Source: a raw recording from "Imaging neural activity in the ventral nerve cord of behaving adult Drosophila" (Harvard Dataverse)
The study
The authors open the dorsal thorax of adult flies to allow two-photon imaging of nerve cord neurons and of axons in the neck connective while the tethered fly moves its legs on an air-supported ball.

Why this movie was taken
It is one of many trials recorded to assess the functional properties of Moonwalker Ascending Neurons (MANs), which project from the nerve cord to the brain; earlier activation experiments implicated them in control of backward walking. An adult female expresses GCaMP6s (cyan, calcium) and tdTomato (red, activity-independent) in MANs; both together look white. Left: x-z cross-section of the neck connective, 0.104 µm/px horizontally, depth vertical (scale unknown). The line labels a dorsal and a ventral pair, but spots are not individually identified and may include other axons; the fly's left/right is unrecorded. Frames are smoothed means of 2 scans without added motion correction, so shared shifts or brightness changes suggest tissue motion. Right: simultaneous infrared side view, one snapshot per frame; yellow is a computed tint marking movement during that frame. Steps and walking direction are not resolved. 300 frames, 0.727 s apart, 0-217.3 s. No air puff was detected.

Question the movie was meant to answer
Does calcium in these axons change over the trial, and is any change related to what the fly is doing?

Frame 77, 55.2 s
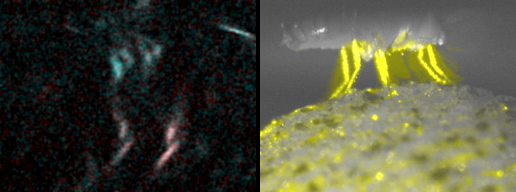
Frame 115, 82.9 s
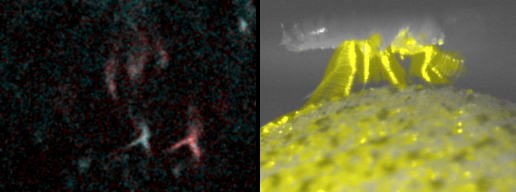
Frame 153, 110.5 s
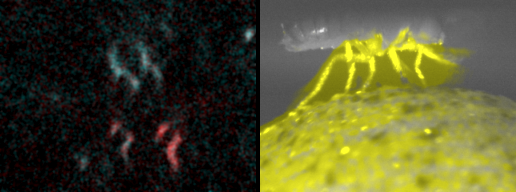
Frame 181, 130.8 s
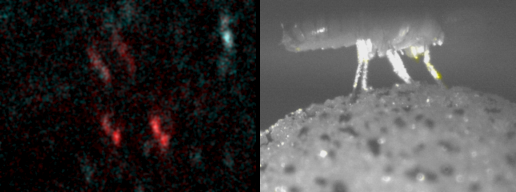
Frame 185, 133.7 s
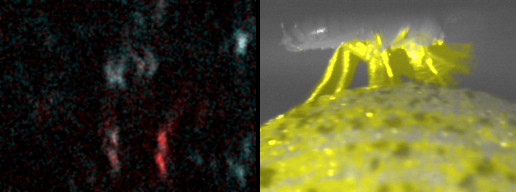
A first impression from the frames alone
Dorsal axons fire together when leg and ball movement is broken, and stay quiet in both sustained walking and long stands. Seen: GCaMP6s rises in both dorsal profiles at about 55-68, 72-78, 84-87, 100-110, 158-168, 170-177 and 181-204 s. It is below tdTomato through almost continuous leg movement (about 5-37 s) and through still or foreleg-only periods (117.7, 130.8, 142-154 s). tdTomato stays in both profiles. Known: GCaMP6s outlasts spiking by seconds, so signal in a short stand can be left over from the preceding bout. Inference: the axons report a particular leg action such as pushing, a failed or reversed step, or a transition, rather than walking as such. A neuron named for backward walking that is nearly silent in long locomotion deserves a quantitative look, although walking direction is not resolved here.

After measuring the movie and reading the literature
Paired nerve fibres: quiet at rest and once while walking
In one fly a pair of nerve-cord-to-brain fibres rose and fell together and stayed quiet in long rests and in one long early stretch of leg movement, but only 3 of its 8 long movement bouts (and 0 of 13 in two other flies) were quiet, and the source paper already links these fibres to pushing down on the ball.

Moonwalker Ascending Neurons carry signals from the nerve cord to the brain. The first reader proposed that their dorsal pair fires in broken movement and stays quiet both in sustained walking and in long stands.

First, what could not be tested: ball direction, ball speed and leg pose are absent from these movies, so no rise was verified as a push, a reversal or a failed step.

What is seen holds up in part. The two dorsal profiles rise together (r=0.963), with calcium varying far more than tdTomato (CV 0.80 against 0.19), and all seven listed rises are present. Long stands are quiet in 7 of 7 cases here and 24 of 25 in three other movies from two flies. Leftover signal in short stands is mostly indicator decay. The quiet stretch at 6-29 s is also genuine: dorsal ratios are at their floor while ventral spots in the same frames are bright, so movement is not hiding the signal.

The general claim fails. Only 3 of 8 long movement bouts in this movie are quiet, and 0 of 13 in the others. The contrast between broken and sustained movement is significant over the whole trial (p=0.033) but disappears once the first 54 s are removed (p=0.59). Counting starts and stops adds nothing beyond curved motion energy in any of four movies. Short bouts are active in only 6 of 14. In fly2, drive instead increases with movement (r=0.60 and 0.70). 'Brokenness' is therefore not the variable, and a slow change in the fly's state is a live rival.

The likely meaning comes from print. The source paper reports left-right correlation of 0.96 and events accompanying rapid anterior-posterior ball rotations as flies extend six legs and push down. A later study finds pushing and backward walking more prominent than forward walking in these neurons. A fly that walked smoothly early and pushed often later would give this movie. That step is inference: spread hind legs in high-signal frames were judged by eye, my posture measures disagreed, and fly2 lacks the low-motion bias seen in the main movie and fly1.

Averaging two scans blurs timing but cannot produce paired green-only rises; the saturating, directionless motion tint can hide different kinds of movement.

I conclude: a partly confirmed observation, already explained in outline by the source paper. The remainder is one quiet early epoch that did not repeat.

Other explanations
Shares overlap and are judgements.
1. Slow change in state or gain between early and late trial: about 25%. Moving drive is 0.01 in 0-54 s, 0.12 in 54-158 s, 0.21 in 158-218 s, and removing 0-54 s removes the sustained-against-broken contrast. Against: quiet and active periods still alternate after 54 s, including quiet short bouts at 121-125 and 155-158 s. May be simply how often the fly pushes.
2. Motion energy (the stated refuter): about 10% as a complete cause. A curved fit explains R2 0.31, 0.20, 0.37, 0.50 in the four movies. Against: the shape differs (linear r -0.07 and 0.28, against 0.60 and 0.70).
3. Stopping or transition signal: about 10%. For: drive is above chance in the 3 frames before offset in fly2 (p=0.000, 0.004) and the main movie (p=0.022); fly1 p=0.085. Against: the main movie also rises after onset (p=0.022), and transition count adds nothing in 4 of 4 movies (p=0.45, 0.14, 0.91, 0.23).
4. Backward walking or reversals: about 20% as a contributor; untestable here, supported by a check.
5. Tissue motion, focus, bleaching: under 3%. Against it: stable tdTomato and ventral signal present in the quiet walking frames. Note that ventral and dorsal ratios correlate 0.28 in the main movie but 0.62 and 0.52 in fly2, so a shared component is larger there.
6. GCaMP carry-over explains most signal in short stands, not the rises.

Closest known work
PMC6197219 (opened; source; nearest). Same: same neurons and dataset, paired activity, tied to pushing down rather than walking as such. Differs: event-triggered averages; no contrast of long against broken movement in the passages read.
PMC10076225 (passages opened). Same: MANs more prominent in pushing and backward walking, weaker in forward walking, which often co-occurs with pushing. Differs: OpGCaMP6f, behaviours classified from 3D pose.
PMC11446846 (keyword passages opened). Other neurons (BRK halt neurons) also correlate with ball-pushing or grooming; ball-pushing is called probably special to tethered flies on a ball.
PMC7710706 (not opened; abstract): moonwalker descending-neuron targets.
Left as new: only a description of one trial, 23 s of near-floor dorsal signal during almost continuous movement while ventral spots were bright. It did not repeat.

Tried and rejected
- My first report called the observation confirmed and titled it as quiet in steady movement; bout counts and removal of the first 54 s do not support that.
- Ball-surface height as a push measure: noisy edges, not used.
- Hind-leg posture: first version biased by background subtraction, second inconsistent.
- Start/stop count beyond motion energy: p=0.45, 0.14, 0.91, 0.23.
- Two scripts failed with an indexing error, rerun in a check.
- Six literature searches: nothing on MANs in braking or intermittent walking beyond the papers cited.
- Could processing cause it? Each frame averages 2 scans, is smoothed and 0.727 s long; this blurs fast events and limits timing to about a frame. Fixed contrast makes ratios display units. None explains paired green-only rises or the bright ventral spots in quiet frames. The 30 fps tint saturates with motion and has no direction, so it can hide differences in how the fly moves. The choice of this trial could exaggerate the pattern.

